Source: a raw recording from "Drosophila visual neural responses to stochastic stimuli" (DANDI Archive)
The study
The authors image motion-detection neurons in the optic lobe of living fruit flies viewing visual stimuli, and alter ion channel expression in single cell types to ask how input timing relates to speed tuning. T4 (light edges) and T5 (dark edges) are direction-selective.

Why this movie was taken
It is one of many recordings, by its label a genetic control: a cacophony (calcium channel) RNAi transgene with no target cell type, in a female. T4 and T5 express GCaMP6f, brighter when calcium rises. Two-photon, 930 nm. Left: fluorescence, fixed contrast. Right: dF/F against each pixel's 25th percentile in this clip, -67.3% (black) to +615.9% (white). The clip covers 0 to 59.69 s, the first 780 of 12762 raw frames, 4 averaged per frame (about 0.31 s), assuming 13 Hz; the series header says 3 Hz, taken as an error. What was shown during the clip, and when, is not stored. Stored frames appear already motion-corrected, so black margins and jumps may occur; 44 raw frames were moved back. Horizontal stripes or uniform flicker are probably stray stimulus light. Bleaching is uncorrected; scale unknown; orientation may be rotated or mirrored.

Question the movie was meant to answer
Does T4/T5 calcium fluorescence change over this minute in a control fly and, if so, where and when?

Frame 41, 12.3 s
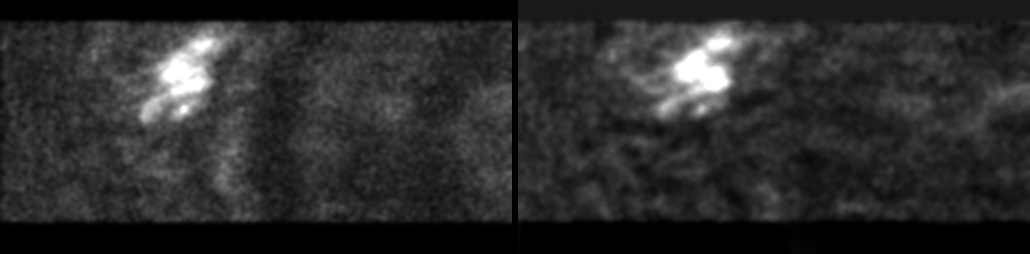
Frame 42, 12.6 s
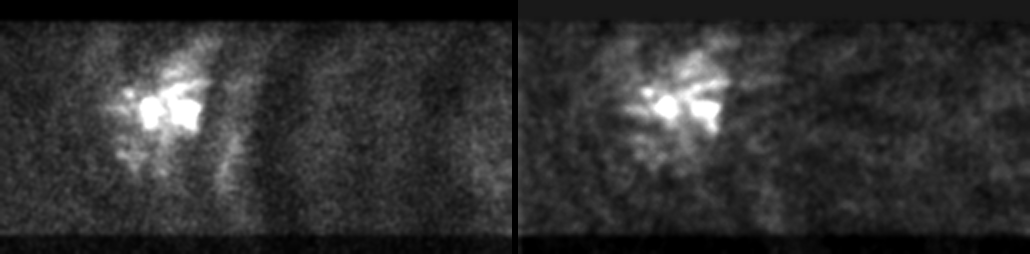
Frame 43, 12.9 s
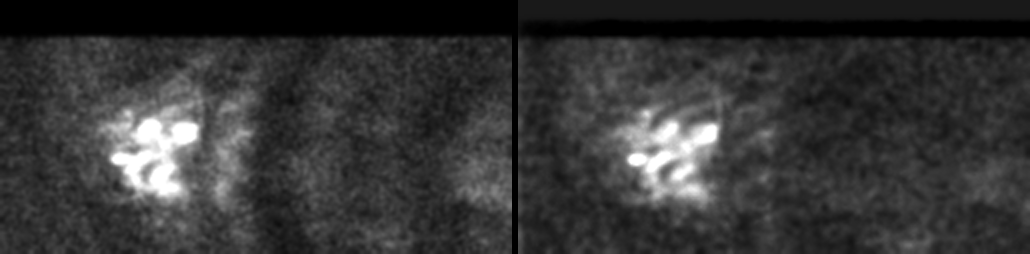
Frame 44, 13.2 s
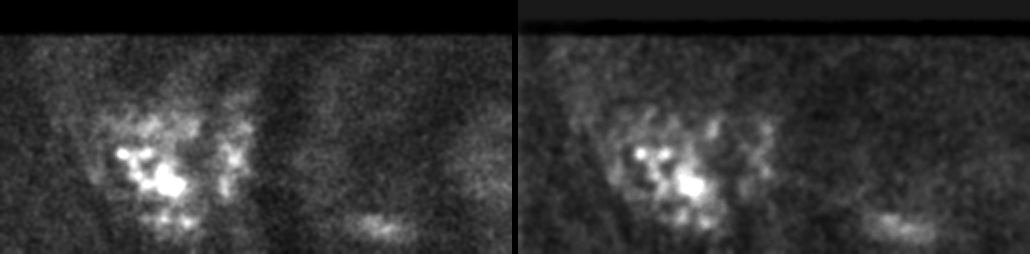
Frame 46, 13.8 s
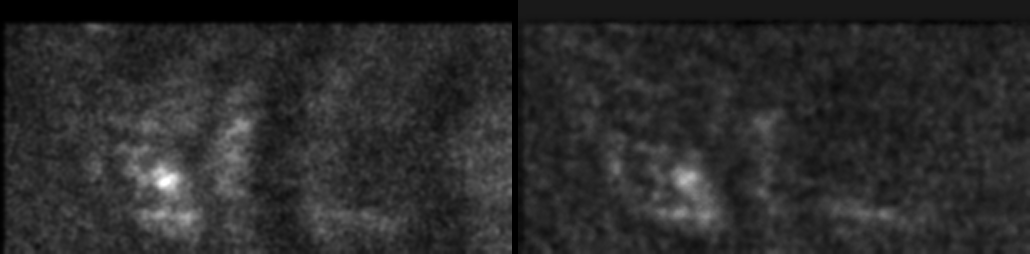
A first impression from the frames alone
Opposite sweep directions in two adjacent strips. Seen: activity travels away from the landmark spot at 11.7-13.2 s and 24.3-25.8 s, mainly in neurites beside the band. At 34.8-36.0 s and 47.1-48.0 s it travels toward the landmark spot, mainly in the band. Each strip is dominant for one direction over two sweeps. Known: neighbouring lobula plate layers carry opposite preferred directions. Inference: these are two such layers, caught without stimulus information. Focal shifts and weak activity in the other strip keep this tentative.

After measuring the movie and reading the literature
Neighbouring strips of motion cells favour opposite directions
In this one-minute recording, two touching strips of motion-detecting nerve fibres in a fly's brain lit up in waves running opposite ways (four of four sweeps checked), most likely because each strip serves one direction of visual motion, which is already textbook organisation.

The decisive tests cannot be run here: no stimulus log, layer marker or z-stack is stored. What follows shows opposite direction preference in two strips; calling them layers is inference.

T4 and T5 neurons report the direction of moving light and dark edges, and their terminals form four lobula plate layers, one per direction. The first reader saw activity run one way through neurites beside a bright band and the other way through the band.

The pixels agree in 4 of 4 sweeps. In frames 38-46 and 78-89 activity moves away from the landmark spot at about 120 px/s, 3.8 and 1.9 times stronger in the neurites. In frames 113-121 and 152-162 it moves toward the spot at about 133 px/s, 1.8 and 2.3 times stronger in the band. The border is similar with and without registration, except in one of eight combinations. Bright patches overlap between frames, so averaging did not create the direction.

Stray light partly replaces the missing log: the background brightens, dims, brightens and dims, in register with the four sweeps. Each strip therefore dominates one light and one dark epoch, and the two direction maps agree beyond a spatial-shift null. This fits T4 and T5 terminals sharing a layer and argues against a polarity difference.

In other flies I drew regions from light epochs and tested dark epochs. Touching, oppositely sweeping regions appear in 2 of 5 movies (2733 and 2661), with one weak p value and one marginal map test; 2399 and 2339 have repeatable maps but no adjacent pair; 3057 has no repeatable map.

Several results count against a clean picture. Each strip also carries a weaker sweep in the other's direction, in all four events. Extra partial sweeps occur in the band at frames 29-37 and the neurites at 107-114; they follow the strip's own direction, yet imply more than one moving component per light epoch. In the automatic test the neurite strip split, and its upper part gave only r 0.38-0.55 in the dark epoch. Overlap, mixed layers or real null-direction responses could explain these; I did not separate them.

The nearest opened papers, PMC5582866 and PMC5047565, describe this organisation with known stimuli. The source paper could not be opened, so whether it plots this is unknown. I judge the observation real, the two-layer reading likely (about 85%) but not directly tested, and the biology already known.

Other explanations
1. Focus or movement exposing different strips (about 4%). For: residual shifts reach 14 px vertically, and frames 109-118 look different in focus. Against: travel is far larger (about 150-200 px), the border is similar with and without registration, and 2 of 5 other flies repeat it. A shift in depth is not excluded without a z-stack.
2. Stray stimulus light (under 1%). It is a whole-field offset and cannot make fine neurite-shaped, strip-specific sweeps.
3. Strips differ in contrast polarity (T4 vs T5), not direction (about 2%). Against: each dominates one light and one dark epoch.
4. Opposite tuning is real, but strips are not two lobula plate layers, e.g. A is axons or dendrites (about 8%). A's coarse, branched texture leaves this open; also A may mix layers within the main explanation.
5. Averaging, excerpting or display (about 1%). Patches overlap between frames, so no aliasing; the result holds in fluorescence and dF/F. The excerpt does limit it to two sweeps per direction.

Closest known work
Nearest opened: PMC5582866 states, citing Maisak et al. 2013, that T4/T5 project to four lobula plate layers (front-to-back, back-to-front, upward, downward) and T4 and T5 share these directions. Same: adjacent opposite directions, light and dark. Differs: stimulus and layer known there.
PMC5047565 (opened): GCaMP5 maps of T4/T5 terminals, specific sublayers for four cardinal directions. Same: direction-specific strips. Differs: gratings with known directions; the passages read do not show a travelling edge.
PMC6797552 (opened): the lobula-to-lobula plate projection keeps the visual axes; bears on retinotopy only.
PMC5997761, PMC6361130 (abstracts only): four layers, four directions.
Maisak et al. 2013 not opened. Left as new: nothing biological; only that this stored clip shows it without a stimulus log.

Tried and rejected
Motion as cause: tested with and without registration. Stray light: subtracted, map remains. Polarity: rejected by epoch order. Aliasing from averaging: rejected. Simple label permutation ignores spatial correlation, so a toroidal-shift null was added: 4 of 6 movies pass p<0.05, 2661 is marginal (0.054), 3057 fails. Per-region permutation p values in checks are optimistic, because neighbouring bins are correlated, and are uncorrected for many tests. 2339 has zeroed margins, so its stray-light trace is broken. A fit in region D right of the gap moves opposite to B at frames 113-121, possibly dendrites; not pursued. Source paper failed to open twice.

